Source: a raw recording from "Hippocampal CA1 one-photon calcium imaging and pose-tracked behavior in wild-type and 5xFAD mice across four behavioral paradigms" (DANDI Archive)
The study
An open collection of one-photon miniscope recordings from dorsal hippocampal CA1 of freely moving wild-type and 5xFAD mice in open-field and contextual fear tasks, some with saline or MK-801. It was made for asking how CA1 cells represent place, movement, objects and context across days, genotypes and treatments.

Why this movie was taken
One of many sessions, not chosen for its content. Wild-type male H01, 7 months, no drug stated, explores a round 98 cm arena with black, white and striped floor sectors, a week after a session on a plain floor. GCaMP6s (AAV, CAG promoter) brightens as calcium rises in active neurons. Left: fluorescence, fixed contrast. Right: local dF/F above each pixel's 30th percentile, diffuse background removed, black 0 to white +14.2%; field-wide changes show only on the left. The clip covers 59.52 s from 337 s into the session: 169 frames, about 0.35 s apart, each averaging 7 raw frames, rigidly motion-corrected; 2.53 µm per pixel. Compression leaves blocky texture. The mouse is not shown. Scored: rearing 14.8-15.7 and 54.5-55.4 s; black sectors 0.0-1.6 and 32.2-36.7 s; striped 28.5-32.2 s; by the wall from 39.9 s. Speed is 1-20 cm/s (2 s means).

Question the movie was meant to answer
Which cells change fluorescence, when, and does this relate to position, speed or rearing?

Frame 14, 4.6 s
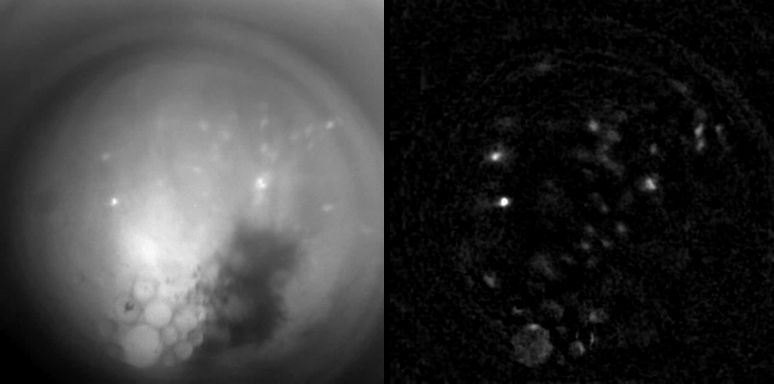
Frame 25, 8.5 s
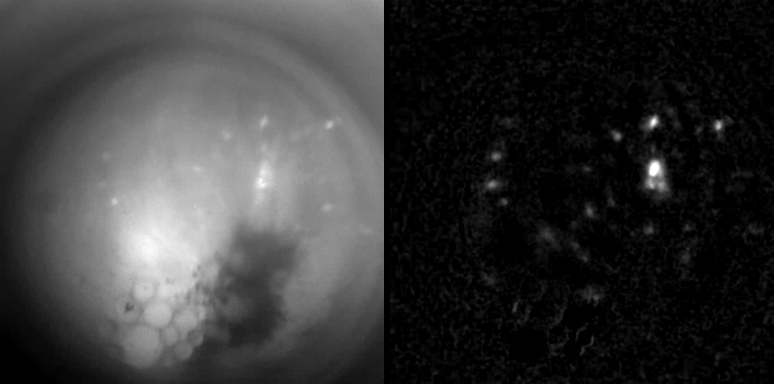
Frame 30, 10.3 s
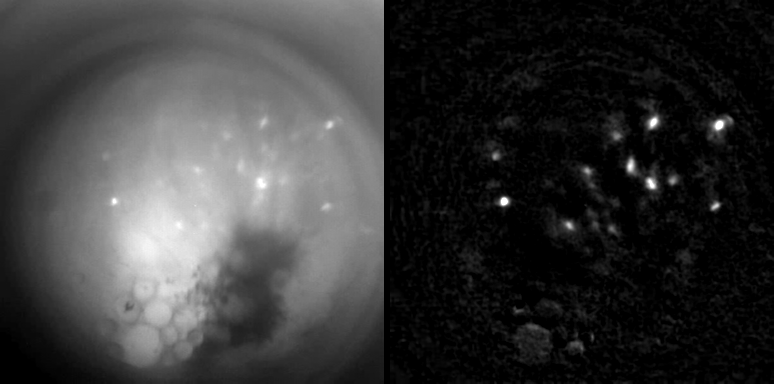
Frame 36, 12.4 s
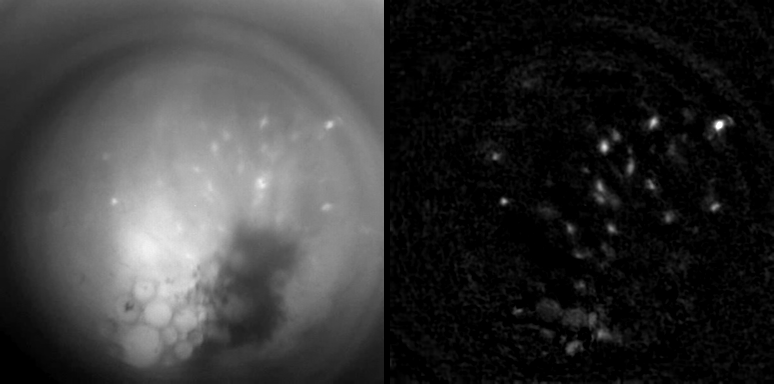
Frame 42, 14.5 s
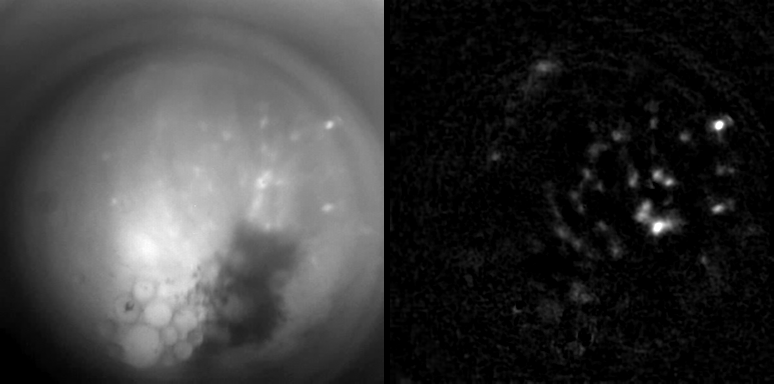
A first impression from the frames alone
One isolated cell switches on and off with running across floors, wall and centre, and has sideways neurites. Seen: it is bright during nearly all fast epochs (about 9-11.7, 21.3-22.3, 24-25.5, 31-34.4, 40-40.7 and 55.6-59.5 s) and dark in slow ones (13-20, 23.4, most of 42-55 s). This holds on black, stripes, wall and centre. Thin lines leave the soma when it fires. Per the notes, its speed correlation is 0.75, the highest of 81 sources, and the line-soma correlation is 0.90. Known: many CA1 interneurons rise with speed, and horizontal oriens/alveus interneurons have sideways dendrites. Inference: probably a locomotion-linked interneuron resolved with its processes in a one-photon recording. The CAG promoter permits interneuron expression.

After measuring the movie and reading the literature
One branching CA1 cell lights up during movement
In one mouse, a brain cell set apart from the others brightens together with a thin branch mostly when the animal moves; the same-looking cell is there a week earlier, again dim when the mouse is slow, but then its brightness follows speed only weakly.

The tests that would settle identity, a label or a depth, cannot be run here, and the test for a graded speed signal failed in the second session. What follows concerns one cell in one mouse.

In this clip the first reader is right about the pixels. The cell's brightness follows 2 s speed with r 0.78, first of 87 sources and above any time-shifted source (0.65). It is above its mean in 11 of 13 fast bins and below it in 11 of 11 slow ones, two of them marginally. Centre occupancy, image shift, display clipping and the population mean do not remove the relation. It is weak at the start despite 20 cm/s, so it is graded and not a strict switch.

The downward line is its own process: it brightens with the soma at r 0.90, against 0.14 in a neighbouring strip. The movie of this mouse from a week earlier has a cell at the matching place with the same bent line. The match rests on 31 of 86 other sources falling into register, against 6 at a typical shift, and on a line map correlation of 0.71 against at most 0.42 when misaligned. A vessel would not share the soma's signal. The leftward streak is less certain, because lens blur could point the same way.

That earlier movie narrows the behavioural claim. Slow bins are again dim (2 of 2), but fast bins are bright in only 11 of 23. Speed r is 0.40, rank 15 of 93, and zero among moving bins; the process alone gives 0.20. Another cell is the more repeatable speed correlate. Movement gating fits both movies better than a speed signal. Looking back, bins of rising speed were bright in 11 of 11 and steady fast bins in 8 of 18, which hints at run starts, but this was not planned and bins are not independent.

A horizontal interneuron is plausible, from isolation, in-plane process and movement gating; a displaced or tilted pyramidal cell is not excluded. Cause is untested.

The nearest paper opened, PMC6428725, already shows soma and dendrite calcium rising together during locomotion in horizontal CA1 interneurons, and PMC9209472 shows many speed-positive GABAergic cells by miniscope. The record does not mention this cell. What is left is a single example of a neurite visible by one-photon imaging in two sessions a week apart. Four movies of other mice gave none among 32 sources inspected.

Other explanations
1. Displaced or tilted pyramidal cell with an in-plane dendrite, or a place cell whose field coincides with runs: about 30%. For: 13.8% of CAMK2A cells are speed-positive in PMC9209472; exact position is not available. Against: active in centre and at wall.
2. Movement artefact: under 3%. Shift regression leaves r 0.74 here and 0.50 in S1; median source r is 0.05. Axial motion is untested.
3. Lines are a vessel, or another source, or optical smear: under 3% for the bent downward line (same form a week apart, flat neighbouring strip). About 25% for the leftward streak, which points radially and may be lens blur.
4. Speed relation by chance selection of the best source: about 10%. For: the first reader chose the highest of many in 60 s, and S1 falls to rank 15 of 93. Against: exceeds every shifted source here (0.78 vs 0.65). In S1 the soma is best-aligned out of 30 (p 1/30, the smallest this test can give); joint p 0.001 (1 of 900) includes the selected clip.
5. General population arousal: about 5%. For: S1 population r is 0.65. Against: partial r given the population stays 0.77 and 0.49.
6. Another cell, (197,169), is a more repeatable speed correlate: 0.69-0.70 in both clips. This cell is therefore not the best speed cell over both sessions.

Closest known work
Nearest, PMC6428725 (opened): two-photon imaging of horizontal CA1 oriens/alveus interneurons with dendrites in the focal plane; soma and dendrite calcium rise together in locomotion; soma activity correlates with speed in 6 of 9 cells. Same: soma-process coupling, locomotion, in-plane processes. Differs: head-fixed, two-photon, cells chosen by layer and shape.
PMC9209472 (opened): miniscope, freely moving mice; 33.8% of VGAT and 13.8% of CAMK2A cells speed-positive; abstract reports stable speed encoding between days in GABAergic cells. Same: method and behaviour. Differs: genetic identity; passages read did not mention neurites.
PMC10808551 (opened): 63.7% of CA1 PV and 56.6% of SOM interneurons positively speed-correlated, two-photon in virtual reality.
PMC6989659, PMC6850773, PMC8775446: search only, not opened.
Left as new: one example of a neurite seen by one-photon miniscope in both of two sessions a week apart. No general claim.

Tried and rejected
- Rejected as explanations: image shift, display saturation, repeated frames, centre/wall confound, population mean.
- Rejected as claims: strict on/off switch; proportional speed signal in both sessions; best speed cell in both sessions.
- Speed convolved with a decay kernel did not help: 0.53-0.68 here against 0.66 unconvolved, 0.15-0.33 in S1 against 0.35.
- A far-left group of speed-linked cells: no; (105,156) has r 0.61 but (138,92) and (138,114) are -0.57 and -0.52.
- Cells with processes in four other mice: none of 32 sources inspected; weak negative.
- Could processing have made it? The left panel (no baseline subtraction) gives the speed relation and the lines, so the dF/F display did not. Seven-frame averaging (0.35 s) and 2 s speed bins blur onset timing; lossy compression adds blocks but would not repeat one bent line a week apart. The one-minute excerpt can inflate r, and the fall to 0.40 in S1 shows how much it varies.
- Not testable here: whole session, frame-rate speed, exact position, head direction, axial motion, cell identity.

